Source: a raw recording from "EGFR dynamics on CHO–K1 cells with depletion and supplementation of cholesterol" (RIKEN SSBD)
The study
The authors record GFP-tagged epidermal growth factor receptor (EGFR-GFP) in the glass-facing membrane of living CHO-K1 (Chinese hamster ovary) cells, to examine how membrane cholesterol affects the receptor's lateral diffusion and clustering. The collection covers control cells and cells treated with methyl-beta-cyclodextrin (MbCD, depletes cholesterol), each with and without EGF, and cells given cholesterol back, with EGF only. Each movie is a different field, not a before-and-after pair.

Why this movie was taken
It is the control without EGF: no cholesterol depletion or addition. The file has no archive record of its own; its condition comes from its name, and sample, scale and frame rate are inferred from the other recordings. Single-molecule TIRF, one greyscale panel of GFP fluorescence. A spot on a cell may be one receptor or several unresolved ones; spots outside cells may be background particles. 768 x 768 pixels, 0.072 µm per pixel (55 µm across); 30 frames at 30 per second, about 1 s. Frames are spatially smoothed, without time averaging or bleaching correction; contrast is fixed, so brightness cannot be compared between movies. Fine grain and faint lines are probably camera noise.

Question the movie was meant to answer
How are EGFR-GFP spots distributed, and how do they behave over about one second, in untreated, unstimulated cells?

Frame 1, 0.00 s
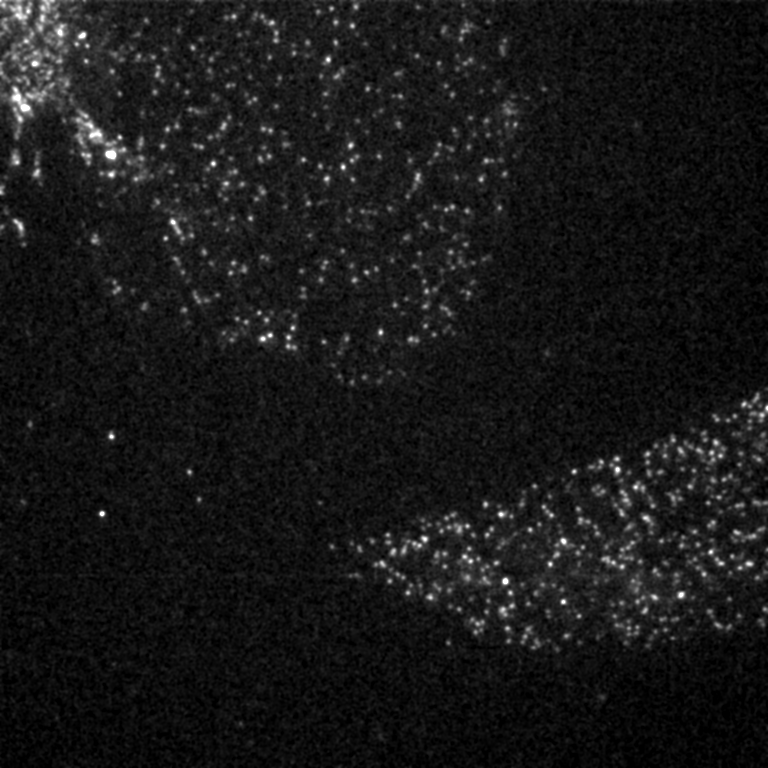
The system is the glass-facing plasma membrane of CHO-K1 cells, which are known to make little or no EGFR of their own, so EGFR-GFP is essentially the receptor population here. TIRF excites only about the lowest 100–200 nm, so the signal comes from receptors in or just above that membrane. In other work, unliganded EGFR diffuses as monomers and some preformed dimers, slowed by the cortical actin skeleton and by cholesterol-dependent membrane organisation; EGF favours active dimers and larger clusters, which signal and are internalised. This control asks how receptors are arranged and move with normal cholesterol and no added ligand.

At this instant the receptors lie as discrete spots scattered across at least two cell footprints. The tapered cell carries them more densely than the broad, sparsely dotted one, probably because expression differs between cells. Most spots are dim, but a few are much brighter and could hold several receptors, in clusters or endocytic structures. A third, crowded cell or cell region has signal too dense to resolve, with thin receptor-bearing strands at its edge that are probably retraction fibres or filopodia. The few spots on bare glass may be background particles. Mobility cannot be judged from one frame.

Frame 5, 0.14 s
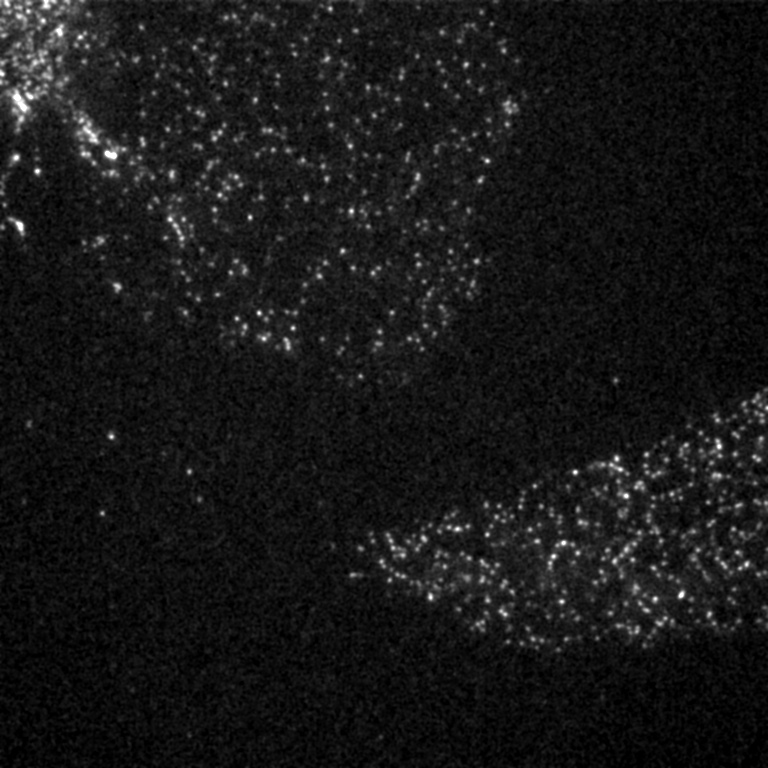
The receptors are already reshuffling within the membrane while the cells hold still. Over 0.14 s both footprints keep their outlines and relative receptor densities, yet a little over half of the dim spots in the tapered cell have no counterpart within about 0.14 µm of their earlier positions. That fits lateral diffusion: at about 0.1–0.3 µm²/s, typical for EGFR in other work, a receptor would wander roughly 0.25–0.4 µm in this time, about half the 0.6 µm spacing between neighbours here. Spots crossing, blinking or bleaching would also scramble the pattern, so individual paths are uncertain.

Many of the rest hardly move, and bright spots do so more often than dim ones. Two bright spots inside the tapered cell and the brightest spots beside the crowded region stay put, probably receptor clusters held by the cortex or by endocytic structures. Another bright spot in the tapered cell fades by 0.10 s, through bleaching, dispersal or departure from the evanescent field.

On bare glass, one stationary spot dims abruptly between 0.07 and 0.10 s but persists, as expected if some of several fluorophores bleached.

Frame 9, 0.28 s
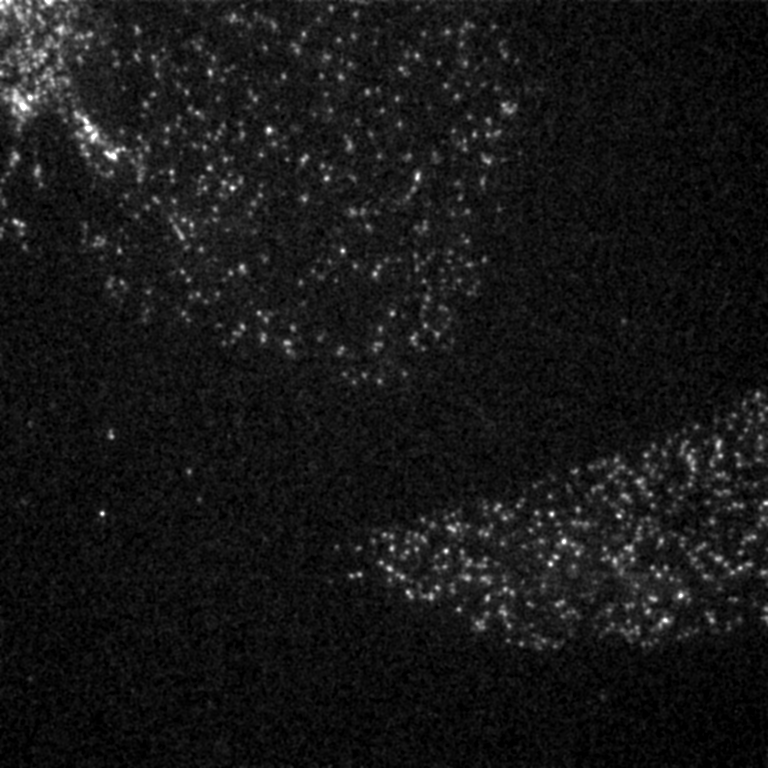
Unstimulated EGFR continues to redistribute, with mobile receptors moving around slow or confined ones. In the tapered cell over half of the dim spots again cannot be matched, yet a short arc of several receptor spots keeps its shape throughout these 0.14 s. Free diffusion would probably have broken it up, so these receptors may be held by the actin cortex or lie along a fold or adhesion. A short, linear array near the broad cell's edge, facing the crowded region, has been present since 0.00 s and also persists, perhaps on a membrane ridge or thin protrusion. The two brightest interior spots in the tapered cell stay put and keep nearly their full brightness, while a bright patch on the strands below the crowded region loses about a third of its signal by 0.21 s.

On bare glass, one fixed spot brightens between 0.17 and 0.24 s while another weakens. Bleaching cannot explain brightening, so GFP blinking may contribute, and the earlier dimming need not have been bleaching. Outlines and overall receptor density hold, with no progressive clustering.

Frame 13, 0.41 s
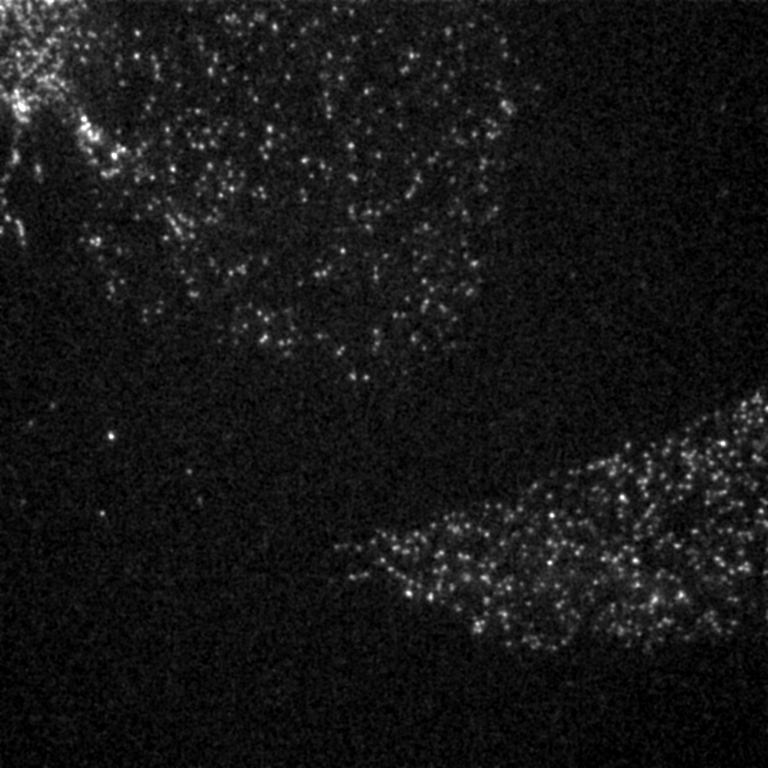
Unstimulated EGFR continues to mix within a stable membrane, while a minority of receptor spots stay in place and change mainly in brightness. In the tapered cell, more than a dozen of the brighter spots keep their sites throughout, including two interior ones about 3.5 µm apart, which fits tethered or confined receptors. The brightest receptor spot of the earlier arc loses over half its signal in a single frame at 0.34 s but stays at its site, as expected if some of several GFPs there bleached or went dark. Another stationary spot becomes prominent at 0.31 s and remains so to 0.41 s, dimming only slightly. A receptor may have joined there, but a fixed spot on bare glass also brightens abruptly between 0.34 and 0.38 s, so GFP blinking is as plausible as recruitment.

A curved row of receptors inside the tapered cell remains recognisable until about 0.38 s, then looks broken up at 0.41 s, so some linear arrangements may be only transient confinement or chance.

At this cell's pointed end, receptors still occupy two thin rows extending past the cell body, as they have since 0.00 s, probably along filopodia or retraction fibres, where diffusion would be channelled along the length. Progressive clustering still does not appear.

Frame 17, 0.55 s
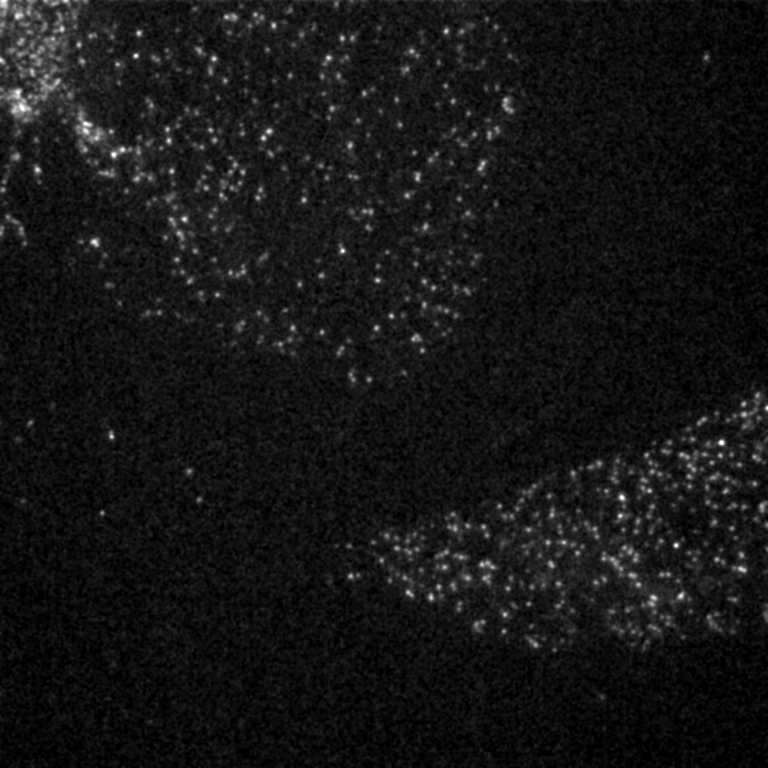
Resting EGFR continues to move through a stable membrane, while the short linear array near the broad cell's edge holds its place. Its bright points shift, and at 0.48 and 0.55 s it looks beaded, but the line stays more than twice as bright as the membrane beside it throughout. Receptors therefore keep occupying the same narrow strip without being locked together, which favours a lasting ridge, fold or cortical barrier over a single stable cluster.

In the tapered cell, two bright interior receptor spots hold their places throughout. Another, bright at 0.45 s, dims by about a third at 0.48–0.52 s and brightens again at the same site at 0.55 s. GFP blinking among a few tethered receptors fits, but a second receptor visiting a trapping site would look similar.

A receptor-poor patch about 2 µm wide in this cell stays almost empty while receptors around it move, probably because membrane there lifts from the glass or excludes receptors. At its tip, the upper protrusion's row thins to one faint spot by 0.55 s while spots on the lower persist. Neither cell shows progressive clustering.

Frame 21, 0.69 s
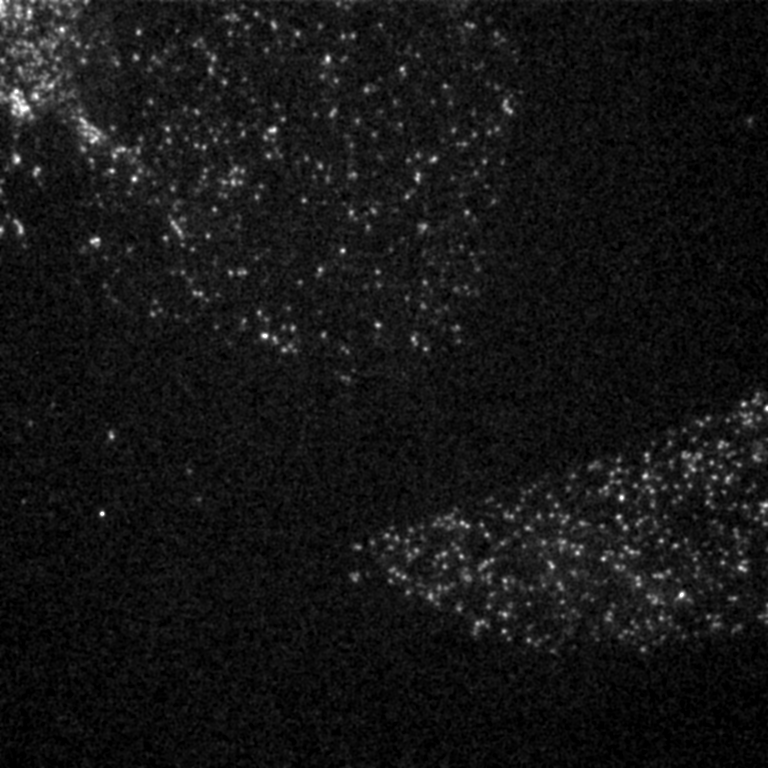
Receptors continue to mark out the line near the broad cell's edge, facing the crowded region, and it now stands out as strongly as at the start. It holds its orientation from 0.59 to 0.69 s while the bright points along it shift, which suggests that a lasting membrane or cortical feature channels or traps receptors even as individuals come and go. A ridge, fold or adhesion about 2 µm long would fit, though TIRF cannot tell which.

In the tapered cell, one bright interior receptor spot is lost by 0.62 s, while another, already bright since 0.31 s, stays in place through 0.69 s. A fixed spot at the broad cell's lower margin nearly vanishes at 0.59 s and brightens sharply at 0.69 s, to a level that site had shown in earlier frames. That could be a receptor joining, but disappearance and return at one place also fits blinking, as does a stationary spot on bare glass that nearly doubles in brightness between 0.55 and 0.59 s.

The brightest receptor spot beside the crowded region has fallen to about half its starting signal by 0.69 s without moving, probably through bleaching. Most other receptors keep redistributing, without progressive clustering.

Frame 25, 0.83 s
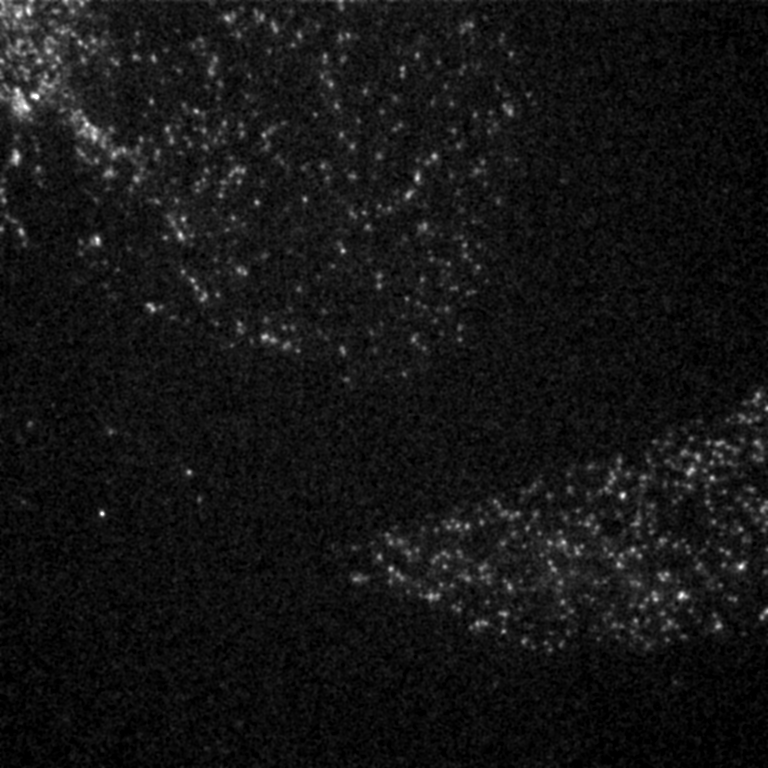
Unstimulated EGFR keeps diffusing through most of the membrane, but the broad cell shows several places where receptors fall into line. Near its edge, a second line about 2 µm long becomes clear from 0.72 s, roughly continuing the first, and remains to 0.83 s although its bright points change. Deeper in the cell, receptors remain along a bent row about 9 µm long that they have occupied, patchily, since 0.00 s; its brightest points now make it easier to see, and at 0.72–0.79 s further spots continue it toward the cell margin. Repeated occupancy of the same tracks argues for underlying ridges, adhesions or actin-bound barriers rather than chance, though the movie does not show which.

In the tapered cell, two bright receptor spots stay put throughout; a third strengthens by 0.72 s and then also holds, consistent with confined receptors or small clusters. The lower-margin brightening noted at 0.69 s fades by 0.79–0.83 s, so it was not lasting recruitment. A fixed glass spot brightens by 0.79 s, keeping blinking plausible. Neither cell shows progressive clustering.

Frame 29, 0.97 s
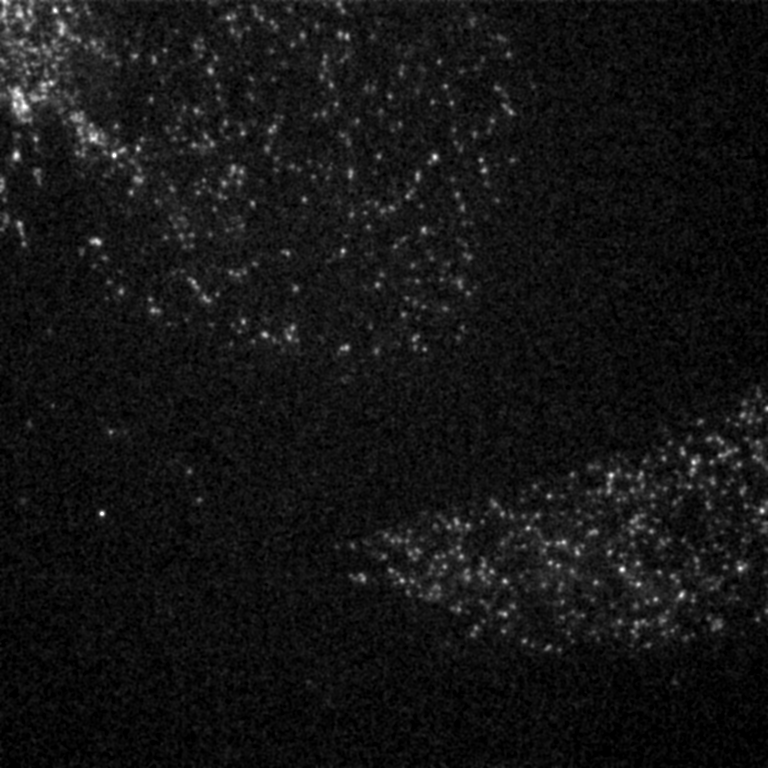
Resting EGFR remains mostly mobile as the recording nears its end, but receptors keep to the interior row in the broad cell. They stay along it through 0.97 s, with the same few bright points at its core, and at 0.86–0.93 s spots again continue the alignment toward the cell margin, about 14 µm in all, though both ends are patchy. A fold, a ridge or an actin-bound barrier could channel or trap passing receptors there. Near the edge facing the crowded region, the lower line holds, while the upper one, nearly unbroken until now, fades from 0.86 s into two loose rows of dim spots. Bleaching without enough fresh receptors arriving, loss of the trapping structure, or membrane lifting from the glass could each explain that.

In the tapered cell, two bright spots stay in place, as expected for confined receptors or small clusters, while another is lost by 0.90 s. A fixed spot on bare glass loses about a third of its signal between 0.93 and 0.97 s, so bleaching and blinking still limit how such losses can be read.

Over about one second, then, unstimulated receptors form a scattered, mobile population with a confined minority, without progressive clustering.

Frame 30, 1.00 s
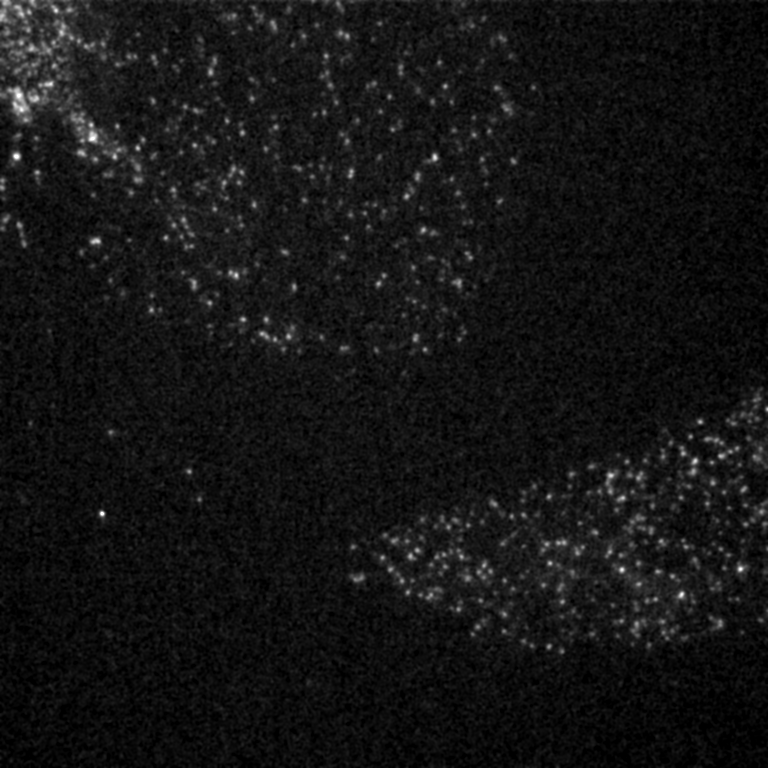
Unstimulated EGFR ends the recording much as it began, scattered and mobile, with a confined minority. Among spots that could be followed for at least a quarter of a second, about a third barely diffuse (below 0.02 µm²/s) and the others average roughly 0.13 µm²/s. Bleaching leaves about a quarter fewer detectable spots than at 0.00 s.

In the broad cell, near the edge facing the crowded region, receptors lie in two short, roughly parallel rows of dim spots at the upper line's site, without restoring the bright line seen earlier. The lower line separates into distinct spots, and the long interior row keeps its core. Patchy occupancy of fixed ridges or cortical barriers still fits, but single-frame changes could equally be blinking or noise.

At the diffusion rates assumed earlier, a receptor would move only about 0.1–0.2 µm per frame. The bright spot that dims at the crowded region's margin therefore more likely blinked, bleached or left the evanescent field than diffused away. In the tapered cell, two bright spots remain fixed, and the site that went dark by 0.90 s lights up again, which fits blinking or a reused trapping site. No progressive clustering appeared without EGF, though one second cannot exclude slower assembly.

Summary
EGFR-GFP sits in the glass-facing membrane of resting CHO-K1 cells as scattered spots, each one receptor or a few unresolved ones. Over one second the cells barely change shape, so the changing pattern mainly reflects receptors moving within the membrane, plus GFP blinking and bleaching. A little over half of the dim spots in the tapered cell cannot be matched after 0.14 s. Among spots followed for at least a quarter of a second, the mobile ones average about 0.13 µm²/s, within the range reported for EGFR elsewhere. About a third barely move, probably held by the actin cortex, small clusters or endocytic structures.

In the broad cell, a 2 µm line near the edge is occupied from 0.00 s until it fades at about 0.86 s. A second line becomes clear beside it from 0.72 s, and a longer interior row is occupied throughout, so lasting membrane features may trap or channel receptors. Detectable spots fall by about a quarter and dim slightly by 1.00 s, probably through bleaching, but both footprints and their relative densities persist. No progressive clustering appears.

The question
The movie answers this largely for one field. Distribution is clear at 0.00, 0.55 and 1.00 s: receptors form scattered spots, about 0.8 per µm² in the tapered cell and 0.4 in the broad one at the start, with a few brighter spots, some local rows and a crowded region too dense to resolve. Behaviour is a mobile majority and a confined minority: 0.00, 0.14 and 0.28 s show rapid rearrangement of many dim spots, while about a fifth of starting sites still hold a spot at 1.00 s, against a few per cent by chance. Blinking, bleaching and crowding blur individual identities, followed spots favour slow receptors, and cluster sizes were not measured. Tracked the same way, the study's control field with EGF has about 60% of spots barely moving, but one field each cannot establish an EGF effect, and cholesterol effects require more movies.

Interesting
1. Receptors keep to fixed lines in the broad cell, near its edge (0.00–0.83 s) and in its interior (0.00–1.00 s). The interior row is brighter than any of 400 randomly placed copies of its path. Folds, adhesions or cortical actin could trap or channel receptors. I am fairly confident in the lasting occupancy, much less in the cause. Simultaneous imaging of actin, paxillin and a membrane dye would test this.

2. Receptors occupy thin rows beyond the tapered cell's tip from 0.00 s, and the lower row lasts to 1.00 s. They may lie on filopodia or retraction fibres, where diffusion would be nearly one-dimensional. I am fairly confident they extend past the cell body, unsure of the structure. A membrane marker and single-particle tracking would help.

3. A patch of the tapered cell about 2 µm wide stays poor in receptors while those around it move. Membrane may lift from the glass there, or receptors may be excluded. My confidence is low to moderate. A uniform membrane label and interference reflection microscopy would separate these.

